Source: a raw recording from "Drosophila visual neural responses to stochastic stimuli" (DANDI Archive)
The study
The authors image motion-detection neurons in the optic lobe of living fruit flies viewing visual stimuli, and alter ion channel expression in single cell types to ask how input timing relates to speed tuning. T4 (light edges) and T5 (dark edges) are direction-selective.

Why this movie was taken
It is one of many recordings, by its label a genetic control: a cacophony (calcium channel) RNAi transgene with no target cell type, in a female. T4 and T5 express GCaMP6f, brighter when calcium rises. Two-photon, 930 nm. Left: fluorescence, fixed contrast. Right: dF/F against each pixel's 25th percentile in this clip, -67.3% (black) to +615.9% (white). The clip covers 0 to 59.69 s, the first 780 of 12762 raw frames, 4 averaged per frame (about 0.31 s), assuming 13 Hz; the series header says 3 Hz, taken as an error. What was shown during the clip, and when, is not stored. Stored frames appear already motion-corrected, so black margins and jumps may occur; 44 raw frames were moved back. Horizontal stripes or uniform flicker are probably stray stimulus light. Bleaching is uncorrected; scale unknown; orientation may be rotated or mirrored.

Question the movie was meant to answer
Does T4/T5 calcium fluorescence change over this minute in a control fly and, if so, where and when?

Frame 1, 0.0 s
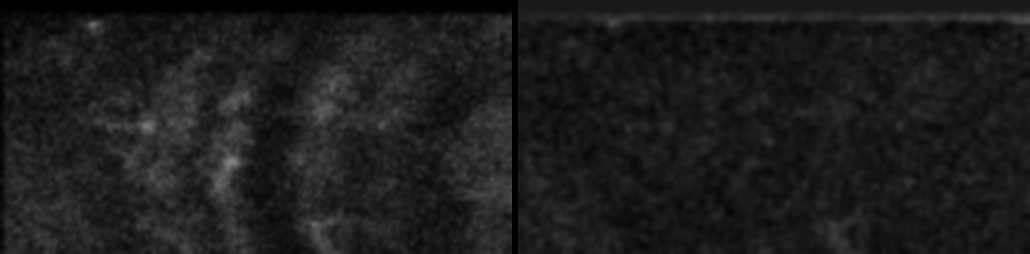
T4 and T5 neurons are the first strongly direction-selective cells in the fly's motion pathway, and their calcium is near its resting level as the clip opens. T4 dendrites in the medulla compare inputs about light edges arriving from neighbouring points in visual space, and T5 dendrites in the lobula do the same for dark edges. Each cell sends its axon to one of four lobula plate layers, according to its preferred direction. Motion that way depolarises the cell, calcium enters through voltage-gated channels and GCaMP6f brightens.

The study asks how input timing sets speed tuning. Cacophony is the calcium channel pore subunit that drives transmitter release at fly synapses; here its RNAi has no target cell type, so the circuit's channels should be intact and its responses serve as a reference.

At this moment GCaMP6f is dim and patchy along curved bands split by a dark gap, with a few brighter spots that are probably axon terminals or neurite bundles; the bands could be lobula plate layers or separate neuropils, and T4 cannot be told from T5. The dF/F is low nearly everywhere, with at most a faint rise at a forked patch beyond the gap, so no strong population response is under way. The strip along the edge comes from motion correction.

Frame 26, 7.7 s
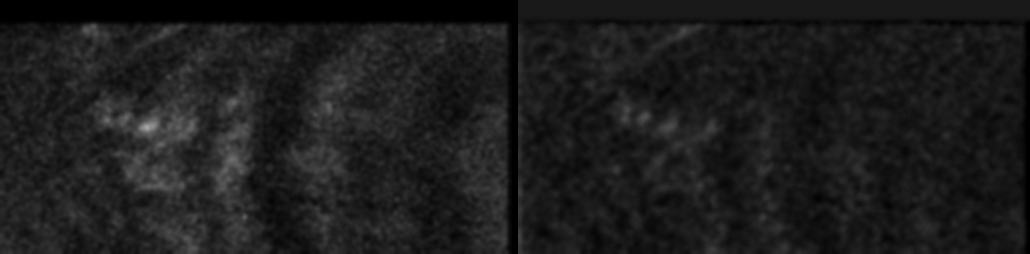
T4 and T5 stay near resting calcium over these seconds: the bands on both sides of the dark gap keep their layout and GCaMP6f shows no sustained rise across them. From about 0.6 to 1.5 s the band bordering the gap and a few spots beside it brighten slightly, then fade. The tissue hardly moves during this flare, and three of four other flies imaged in the same study brighten at the same moment. A weak calcium transient to a shared visual event therefore fits better than tissue movement, though an effect of the scan starting is not excluded.

The brain itself does move, probably through muscle activity or pulsation in the living fly. At 2.2 to 2.5 s the bands blur and shift, then return by 2.8 s. By 7.7 s a row of bright spots, perhaps terminals or neurite bundles, stands out on the far side of the band from the gap. A thin oblique process has also come into view, so a change in focal plane is at least as likely as calcium entry.

The forked patch noted at the start fades within about half a second while the neuropil around it stays in place. Calcium left over from earlier activity, or a small focus change, could explain that; slip within the image plane does not.

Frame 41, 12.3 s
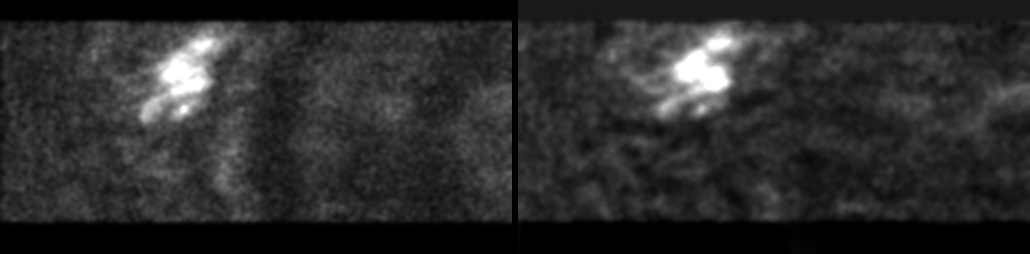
T4 and T5 neurons now show their first convincing calcium responses, in small groups rather than across the population. Between about 8.6 and 9.8 s, GCaMP6f brightens in a kinked stretch of the band bordering the gap and in a cluster at the tissue edge nearby, while a diffuse patch rises beyond the gap toward the opposite end. The band stretch fades through 10.8 to 11.7 s. The signal beyond the gap persists at that opposite end and is joined by a patch on the band side. By 12.3 s a branched cluster beside the band is at the top of the dF/F range (roughly sixfold above baseline), while most of the neuropil stays dim.

Over the same seconds a diffuse background rises everywhere, the dark gap included, by a similar amount over dim and bright tissue, and it rises at about this time in other flies of the study. It is therefore probably stray stimulus light, which suggests that the scene is brightening. Light edges moving across it would drive mainly T4, and because T4 and T5 are arranged retinotopically, groups would light up in turn; that reading is inferred, since the stimulus is not stored.

The brain is moving too: the last frame was shifted enough to bare both edges. However, so bright a cluster is poorly explained by movement alone, though movement may distort its shape and size.

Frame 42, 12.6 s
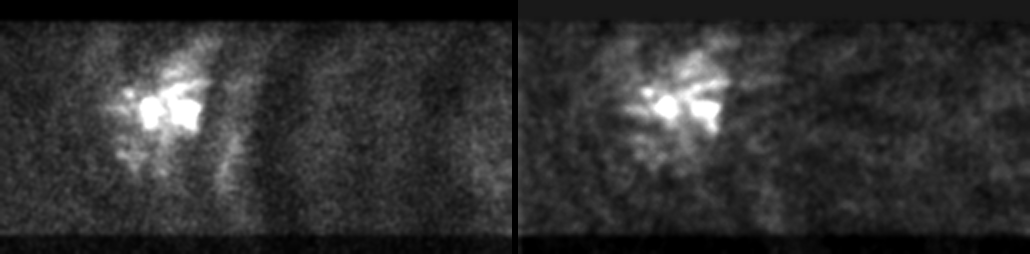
The calcium response passes to a neighbouring set of T4/T5 neurites, as if activity were travelling along the tissue parallel to the band. The upper part of the cluster that was brightest at 12.3 s has dropped to a moderate glow. Just beyond its other end, GCaMP6f is now at the top of the dF/F range in two compact patches, probably terminals or dendrite clumps, with a thin process above them and a small spot on the side away from the gap.

The texture of the neuropil beyond the gap barely shifts between these frames, whereas the brightest point advances by about a sixth of the imaged length, so slip of the brain does not explain the displacement. An edge sweeping across visual space would recruit neighbouring retinotopic columns in this order, but that remains a guess. The old patch fades quickly for GCaMP6f, whose signal in other fly neurons usually outlasts the calcium by a few hundred milliseconds. A small change in focal depth may therefore contribute, and the motion correction did change between these frames.

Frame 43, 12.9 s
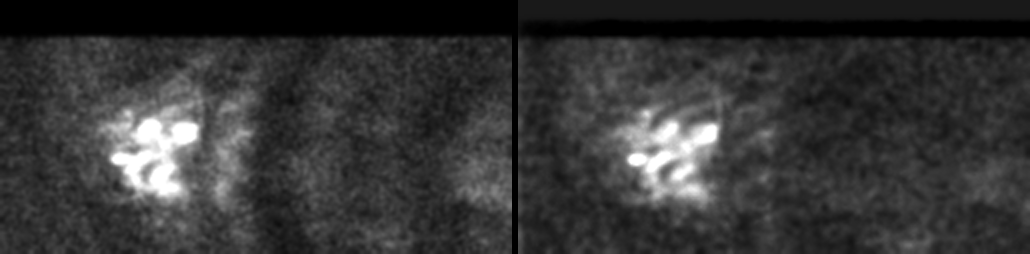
More T4/T5 neurites join the active group, next to the two patches that were brightest at 12.6 s. Those patches stay bright but become more compact, the thin process above them dims, and several spots and slanting rods beyond them, faint or absent a moment ago, now approach the top of the dF/F range. They are probably terminals or neurite branches, with the dark slits between them being unlabelled or inactive tissue. The band and the neuropil beyond the gap remain much dimmer, so the response is still local.

The brain slips along the band during this step as the motion correction jumps, and the two patches and the small spot beside them are carried with it by the same distance as the inactive neuropil. Tissue slip therefore explains their displacement. Relative to those patches, though, the new rods did brighten, and the active group's leading end advances by well over the distance of the slip, consistent with a spreading calcium response. A focal change could also expose the rods, so a sweep across retinotopic columns remains the likely but unproven reading.

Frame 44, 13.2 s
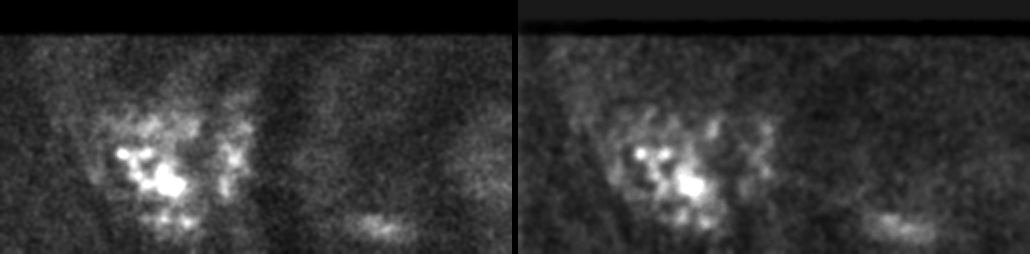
The calcium response moves further along the tissue parallel to the band, and T4/T5 neurites beyond the dark gap brighten again, now at the end toward which the response is travelling. The two patches that led at 12.6 and 12.9 s fall to a moderate glow, while GCaMP6f is brightest in a compact mass farther along, with dimmer spots just past it. The band beside the gap becomes beaded and modestly brighter, and an elongated patch across the gap, barely hinted at before, rises clearly in dF/F.

The tissue barely moved this time, so slip explains less than it did at 12.9 s. Across the gap, activity lay near the landmark-spot end at 11.7 s, was faint in between, and is now at the opposite end, so both sides seem to have carried activity in the same direction. That fits a local stimulus recruiting successive retinotopic columns, possibly in two neuropils or layers serving the same part of visual space; that remains a guess. The slanting rods have given way to rounder spots, so a focal change probably contributes, and could also help explain why the old patches faded so fast.

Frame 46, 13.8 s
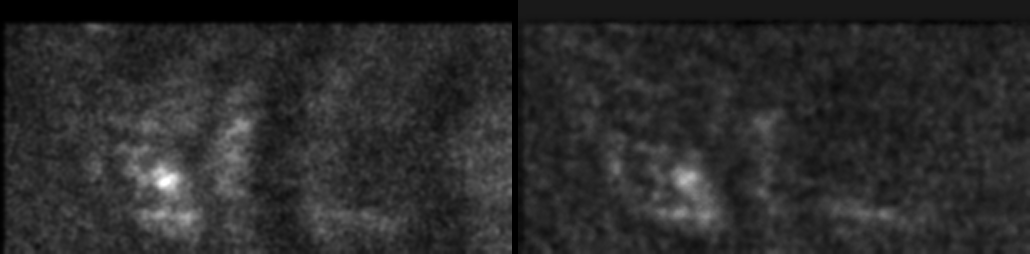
The calcium response is now ending: T4/T5 neurites dim largely in place, and no comparably bright group takes over. The compact mass beside the band loses about a quarter of its GCaMP6f signal in each 0.3 s step, and the two round spots next to it fall by about half in the first step. The row of spots farthest along holds its signal through 13.5 s and fades only by 13.8 s. This later fade fits the earlier order of recruitment, with the last neurites to respond being the last to recover.

Pumps and exchangers probably clear the calcium as excitation stops. GCaMP6f in other neurons decays over a few tenths of a second, so this pace is plausible, but the motion correction changed again and a focal shift may exaggerate the first drop in the spots.

Across the gap, the patch weakens into a thin streak reaching toward the gap, which could be a late, weak response or tissue movement. The band remains visible in fluorescence but has little dF/F, so most of that signal is baseline.

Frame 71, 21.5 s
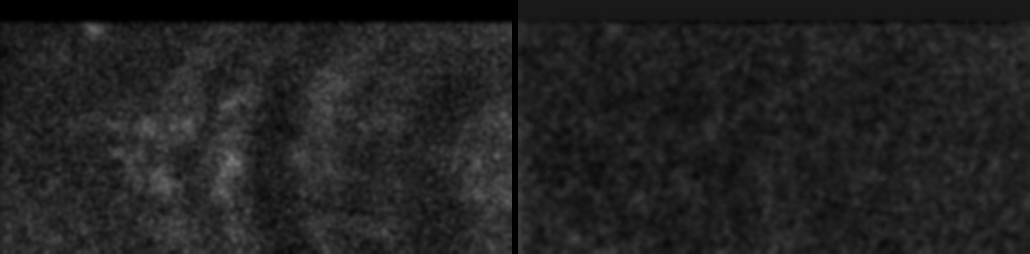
T4 and T5 return to resting calcium over these seconds, after a last flare that shows the response was not quite finished at 13.8 s. At 14.8 to 15.1 s, two joined spots probably belonging to the band beside the gap become the brightest GCaMP6f signal. The whole brain slips at that moment, and the bands appearing across the dF/F are mainly neuropil displaced over darker pixels. The slip alone does not explain the flare, because that stretch of band stays modestly raised after the tissue has returned, so a brief local calcium rise probably adds to it.

The compact mass also stays raised, at about half its 13.8 s excess until 16.3 s, and falls close to baseline by 17.8 s while the band keeps its layout, which favours calcium clearance over movement for this late fade. Such a long tail exceeds typical GCaMP6f decay after brief activity, so weak firing or renewed input probably continued.

From then to 21.5 s dF/F stays flat. The diffuse background, probably stray stimulus light, remains above its level at the start of the clip, so the scene is probably bright but offers little or no effective motion to these cells.

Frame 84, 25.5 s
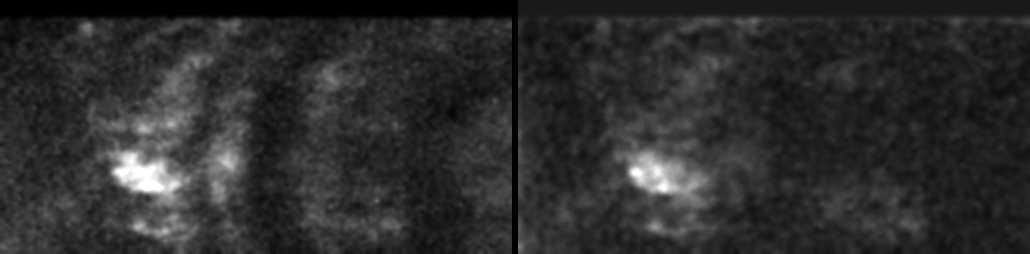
T4 and T5 neurons respond again after their quiet spell, and activity once more travels along the tissue parallel to the band. A weak flare in a few spots beside the band at 23.1 to 23.4 s is gone by 24.3 s, when GCaMP6f brightens in streaks at the far end of the tissue. By 24.9 s a lobed patch farther along and the adjoining band stretch are active; by 25.5 s they have dimmed, and a compact cluster beyond them nears the top of the dF/F range. A faint rise also appears across the gap.

This repeats the order seen from about 11.7 to 13.2 s, at a similar pace of roughly a third of the imaged length per second, which makes repeated sweeps across retinotopic columns more plausible. The diffuse background, probably stray stimulus light, has been falling since about 22 s. The first sweep came with rising light and this one with falling light, so a dark edge exciting mainly T5 is the likely drive here, though the stimulus itself is not recorded.

The tissue did slip, but between 24.9 and 25.5 s a small landmark spot at that far end moves opposite to the bright activity, so slip cannot explain its advance. Focal change may still shape the patches.

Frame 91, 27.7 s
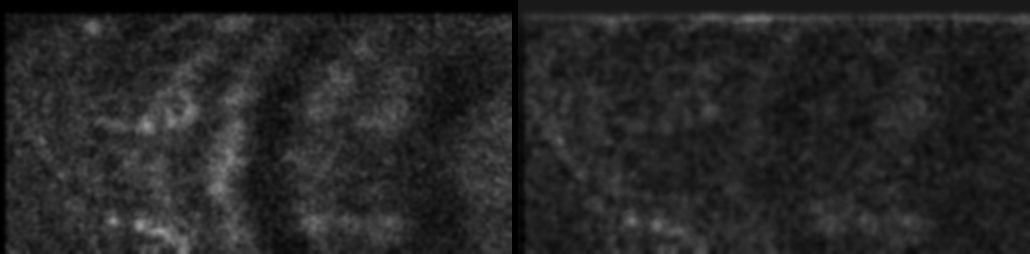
The second calcium response runs its course: activity reaches one last set of T4/T5 neurites, then declines slowly. By 25.8 s the compact cluster has lost much of its GCaMP6f signal, while a row of spots just beyond it, the band beside the gap and an elongated patch across the gap all brighten. The cluster is almost gone by 26.5 s, when the row is the brightest part left.

The row and the patch fade together but take about 1.5 s to lose half their rise, and both are still clearly above rest at 27.7 s. That is slower than calcium clearance and GCaMP6f decay alone would give, so these neurites probably still receive weak input as the stray stimulus light goes on falling.

The last neurites recruited again recover last, as near 13.8 s, which strengthens the case for repeated, ordered drive across retinotopic columns. The near-simultaneous rise across the gap fits two layers or neuropils serving the same part of visual space, still a guess.

The brain slips strongly at 26.8 s, and a small residual displacement explains the thin dF/F streak along the band at 27.1 s. A thin oblique process seen again at 27.7 s suggests that focus changed a little too.

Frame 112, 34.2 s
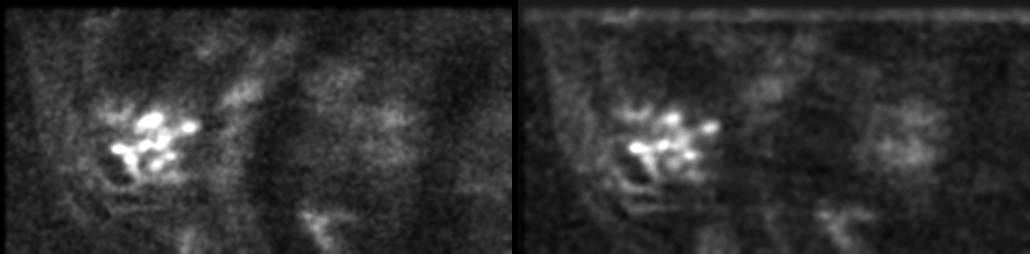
T4 and T5 neurons enter a third calcium response, as strong as the earlier ones, after the slow fade of the second. A few spots beside the band brighten weakly at 29.8 s. At 30.8 s the brain slips, so the banded dF/F is mostly displacement, although an oblique streak also gains fluorescence and may carry some calcium signal. By 32.0 s the tissue is back in place and dim.

GCaMP6f then rises within about two seconds: at 33.2 s the streak, the adjoining band stretch and a group of spots are moderately active together. By 34.2 s the streak has faded while the spots, probably terminals or neurite clumps, reach the top of the dF/F range. Across the gap a diffuse patch rises and moves steadily away from the landmark-spot end, and a forked patch near the gap lights up.

The advance across the gap has the same direction as the earlier sweeps, whereas the spots beside the band brighten largely in place. The diffuse background starts to rise again at about 33 s, so the scene is probably brightening and light edges driving mainly T4 are the likely cause. Thin curved lines appearing beside the spots suggest that focus changed too, yet the spots' brightness far exceeds their resting fluorescence, favouring calcium entry through voltage-gated channels.

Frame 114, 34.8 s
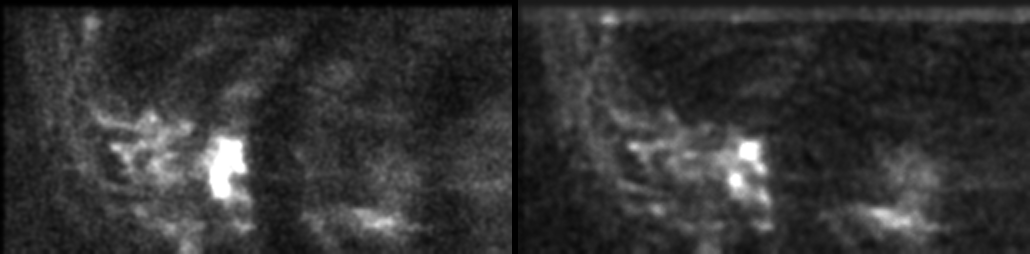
T4 and T5 activity now switches from the spots to the band beside the gap, moving across the tissue on that side rather than along it. The spots hold their GCaMP6f signal through 34.5 s, then fall to a moderate glow by 34.8 s with much of their branching layout intact. Over that same step, the neighbouring band stretch goes from nearly resting to the brightest part of the field, with two foci at the top of the dF/F range.

Because the spots largely keep their place, slip cannot simply have carried their signal into the band. Voltage-gated calcium entry into a second set of neurites is more likely. They could belong to another lobula plate layer tuned to a different direction, or to adjacent columns; both are guesses.

Beyond the gap, activity completes its advance away from the landmark-spot end: the diffuse patch has reached the opposite end, where the forked patch gives way to a brighter elongated one farther from the gap. A small landmark spot reappears at the far end, so a focal change probably contributes and may exaggerate the spots' rapid fading.

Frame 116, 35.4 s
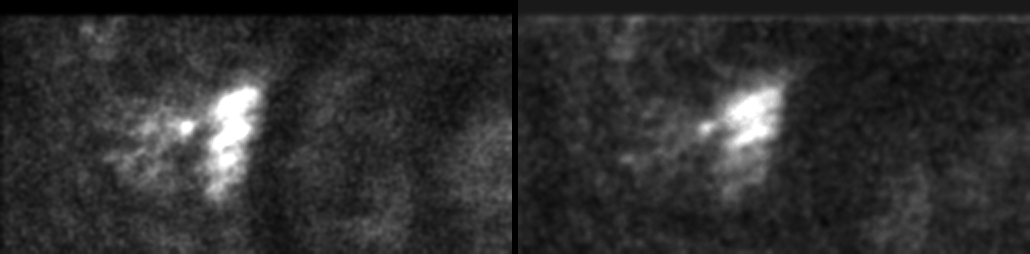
T4 and T5 activity now advances along the band beside the gap, toward the end of the tissue with the small landmark spot. At 35.1 s the two foci have merged into one strongly active stretch. By 35.4 s its leading part is near the top of the dF/F range, while the part first active has dropped to a moderate glow. The landmark spot does not move with the signal, so tissue slip poorly explains the advance.

This seems opposite to the earlier sweeps, which moved away from that end mainly in neurites beside the band. Neighbouring lobula plate layers can carry opposite direction preferences, so a reversal of motion might switch activity from one set to the other; that is a guess without stimulus timing.

The branched neurites fade to a diffuse glow apart from one compact spot, and the patch across the gap nearly vanishes. Calcium clearance probably contributes, but the lost fine detail and changed motion correction suggest a focal shift too.

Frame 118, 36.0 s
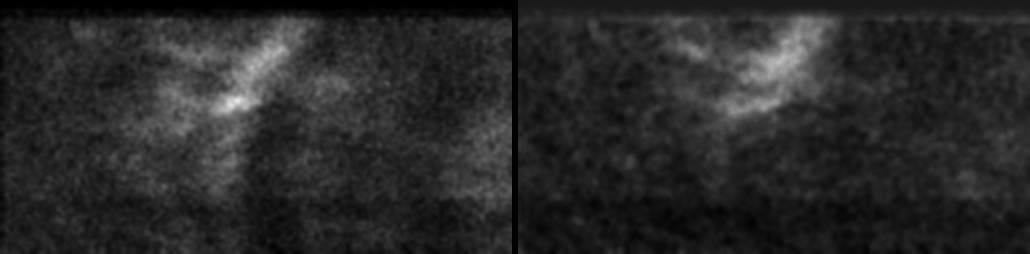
T4 and T5 activity continues along the band toward the landmark-spot end while the response weakens overall. By 35.7 s the part of the band active earliest has faded. The leading focus of 35.4 s remains near the top of the dF/F range, and the stretch beyond it brightens. By 36.0 s GCaMP6f is only moderately raised, but the active stretch now reaches the edge of the imaged tissue, so any further advance would be out of view. A smaller streak beside the band at this end also rises.

Between 35.4 and 35.7 s the landmark and compact spot barely move, so the extension is more likely new recruitment than slip, which supports ordered drive across retinotopic columns in the direction opposite to the earlier sweeps. Calcium clearance probably explains the fading behind the front. The drop by 36.0 s comes with blurring and a changed motion correction, so movement or defocus may exaggerate it. Across the gap dF/F stays low.

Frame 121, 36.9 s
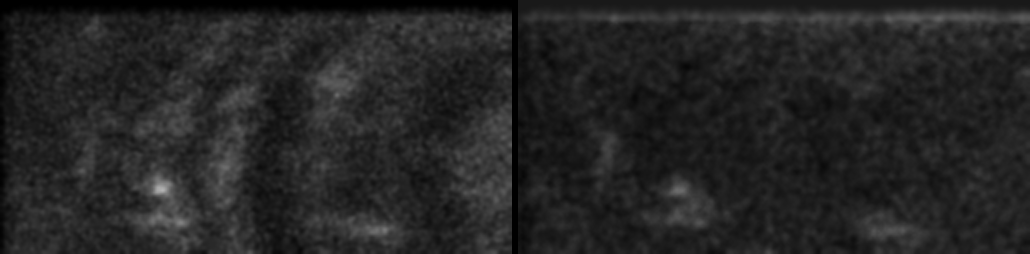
The third response ends in the band as its T4/T5 neurites return to resting calcium within about a second. At 36.3 s the brain slips strongly, so most of the banded dF/F is displaced neuropil. The band end nearest the landmark spot and some patches beside it outshine their usual fluorescence, so the last-recruited neurites are probably still active. By 36.6 s these have collapsed with blurring. By 36.9 s the band and gap are back in clear view with almost no dF/F, which favours real calcium clearance over defocus alone, though the slip may exaggerate the speed.

Modest GCaMP6f signal is present from 36.6 s at the opposite end of the tissue, in a compact spot with a smaller patch beneath it and a streak across the gap. The same neurites kept a residual signal after the first sweep, so this may be weak activity left by the third response rather than a new one. Part of this region was hidden by motion correction at 36.3 s, so its onset is uncertain, and a change in position or focus remains possible.

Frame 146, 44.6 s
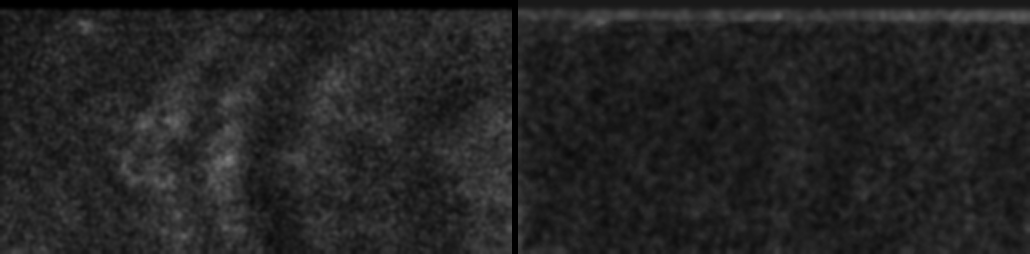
T4 and T5 neurons settle back to resting calcium, and the signal at 36.9 s never spreads into a fourth response. The streak across the gap brightens a little more, peaking at 37.5 to 37.8 s, while the compact spot holds steady; by 38.2 s the spot has lost most of its excess GCaMP6f signal, and by 39.4 s dF/F is nearly flat. Weak residual activity in these neurites, or a change in focus, would explain such a local flare.

From about 41.2 to 42.5 s the same spots and the streak across the gap brighten weakly together, then are gone by 43.4 s without any visible spread along the tissue. Small shared input to neurites on both sides of the gap could do this. However, the brain slips back and forth over the same second, so movement or focus is at least as likely.

By 44.6 s the band and beaded neurites beside it are visible with almost no dF/F, so they show mainly resting fluorescence. The diffuse background, probably stray stimulus light, stays raised through this quiet spell, so the scene is probably bright but provides little effective motion drive.

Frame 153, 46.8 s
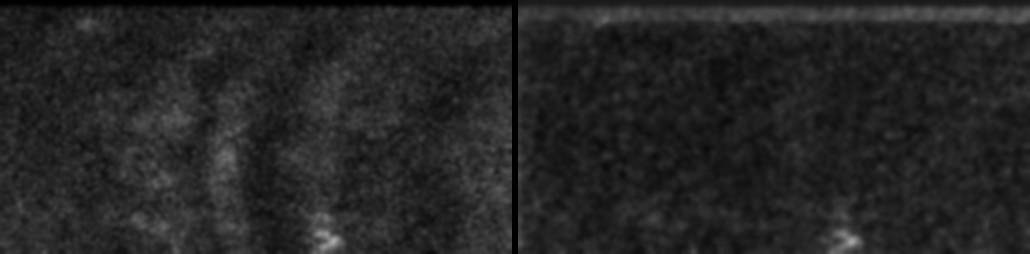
T4 and T5 neurons stay at rest until about 46.2 s, then a small group of neurites beyond the gap begins a new calcium response. GCaMP6f rises in a compact patch there at 46.5 s, at the edge of the imaged tissue farthest from the landmark spot, and by 46.8 s the patch is sharper and brighter, with a faint extension back along the neuropil. The band beside the gap keeps its resting fluorescence with almost no dF/F.

The landmark spot and band hardly move, so tissue slip poorly explains so bright a patch; a focal change remains possible. Calcium entry into a few neurites, probably terminals or dendrite clumps, fits better. More may be active outside the field.

In earlier responses, tissue across the gap mostly rose alongside neurites on the band side. Here it brightens essentially alone, so the two sides need not respond together. They may differ in preferred direction or edge polarity, or see different visual positions; these are guesses.

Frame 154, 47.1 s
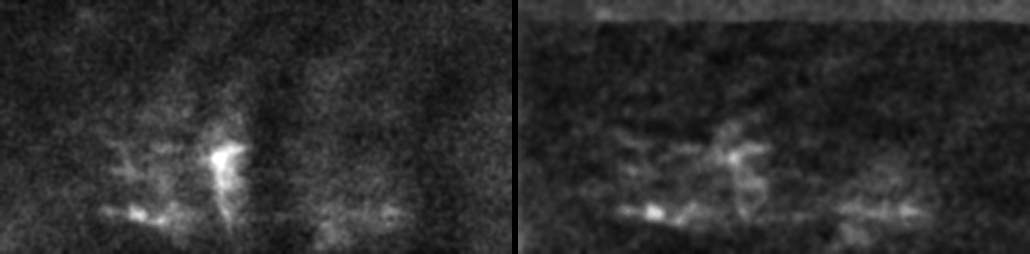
T4 and T5 neurons now respond on both sides of the dark gap, so the local activity at 46.8 s was the start of a fourth broad response, led by the side beyond the gap by about half a second. Within one step, a stretch of the band beside the gap goes from rest to the brightest GCaMP6f in the field, and a row of spots beside it rises even more in dF/F. The band's dF/F is more modest because its resting fluorescence is higher.

Across the gap, the compact patch blurs into a diffuse glow, and a streak farther from the gap lights up.

Calcium entry through voltage-gated channels in several sets of neurites, probably driven by renewed motion or a contrast change, fits better than slip. The tissue does shift along the band, toward the landmark-spot end, but by only a few percent of the imaged length, and displacement cannot create signal this bright from resting tissue. The onset on the band side spans a long stretch at once and shows no clear sweep yet. Features look stretched sideways and the motion correction changed, so movement probably distorts their shapes.

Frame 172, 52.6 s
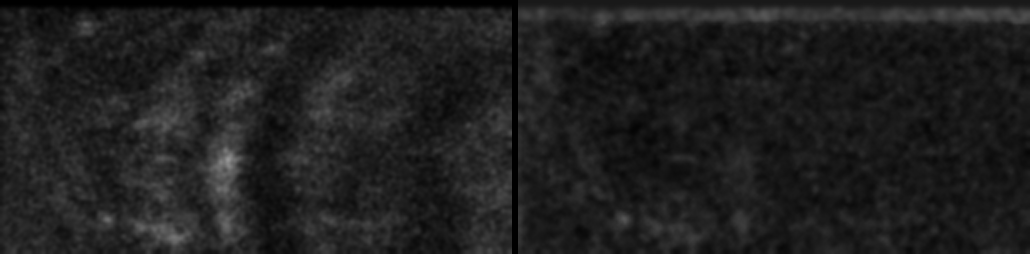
T4 and T5 activity sweeps toward the landmark-spot end on both sides of the gap, then the fourth response dies away. By 48.0 s the spots beside the band have lost their GCaMP6f signal, while the band's active stretch lies farther toward that end. Across the gap, the signal shifts from the far edge to the middle of the neuropil, and by 48.9 s a patch at the landmark-spot end is the brightest in dF/F as the band fades. The direction and the band's pace, roughly a quarter of the imaged length per second, match the band's advance at 34.8 to 36.0 s. Two layers or neuropils receiving the same ordered drive would explain it.

The diffuse background, probably stray stimulus light, falls from about 48 s and is low again by 52 s. The sweep thus precedes and overlaps the start of dimming, which suggests a dark edge driving mainly T5, though the stimulus itself is not recorded.

After near-rest at 49.5 s, the cluster of spots beside the band flares moderately from 49.8 s, peaking near 51 s, with a faint streak across the gap, and fades by 52.3 s without spreading. Weak local input or a focal change could cause this. By 52.6 s the band shows mainly resting fluorescence, so calcium has probably been cleared.

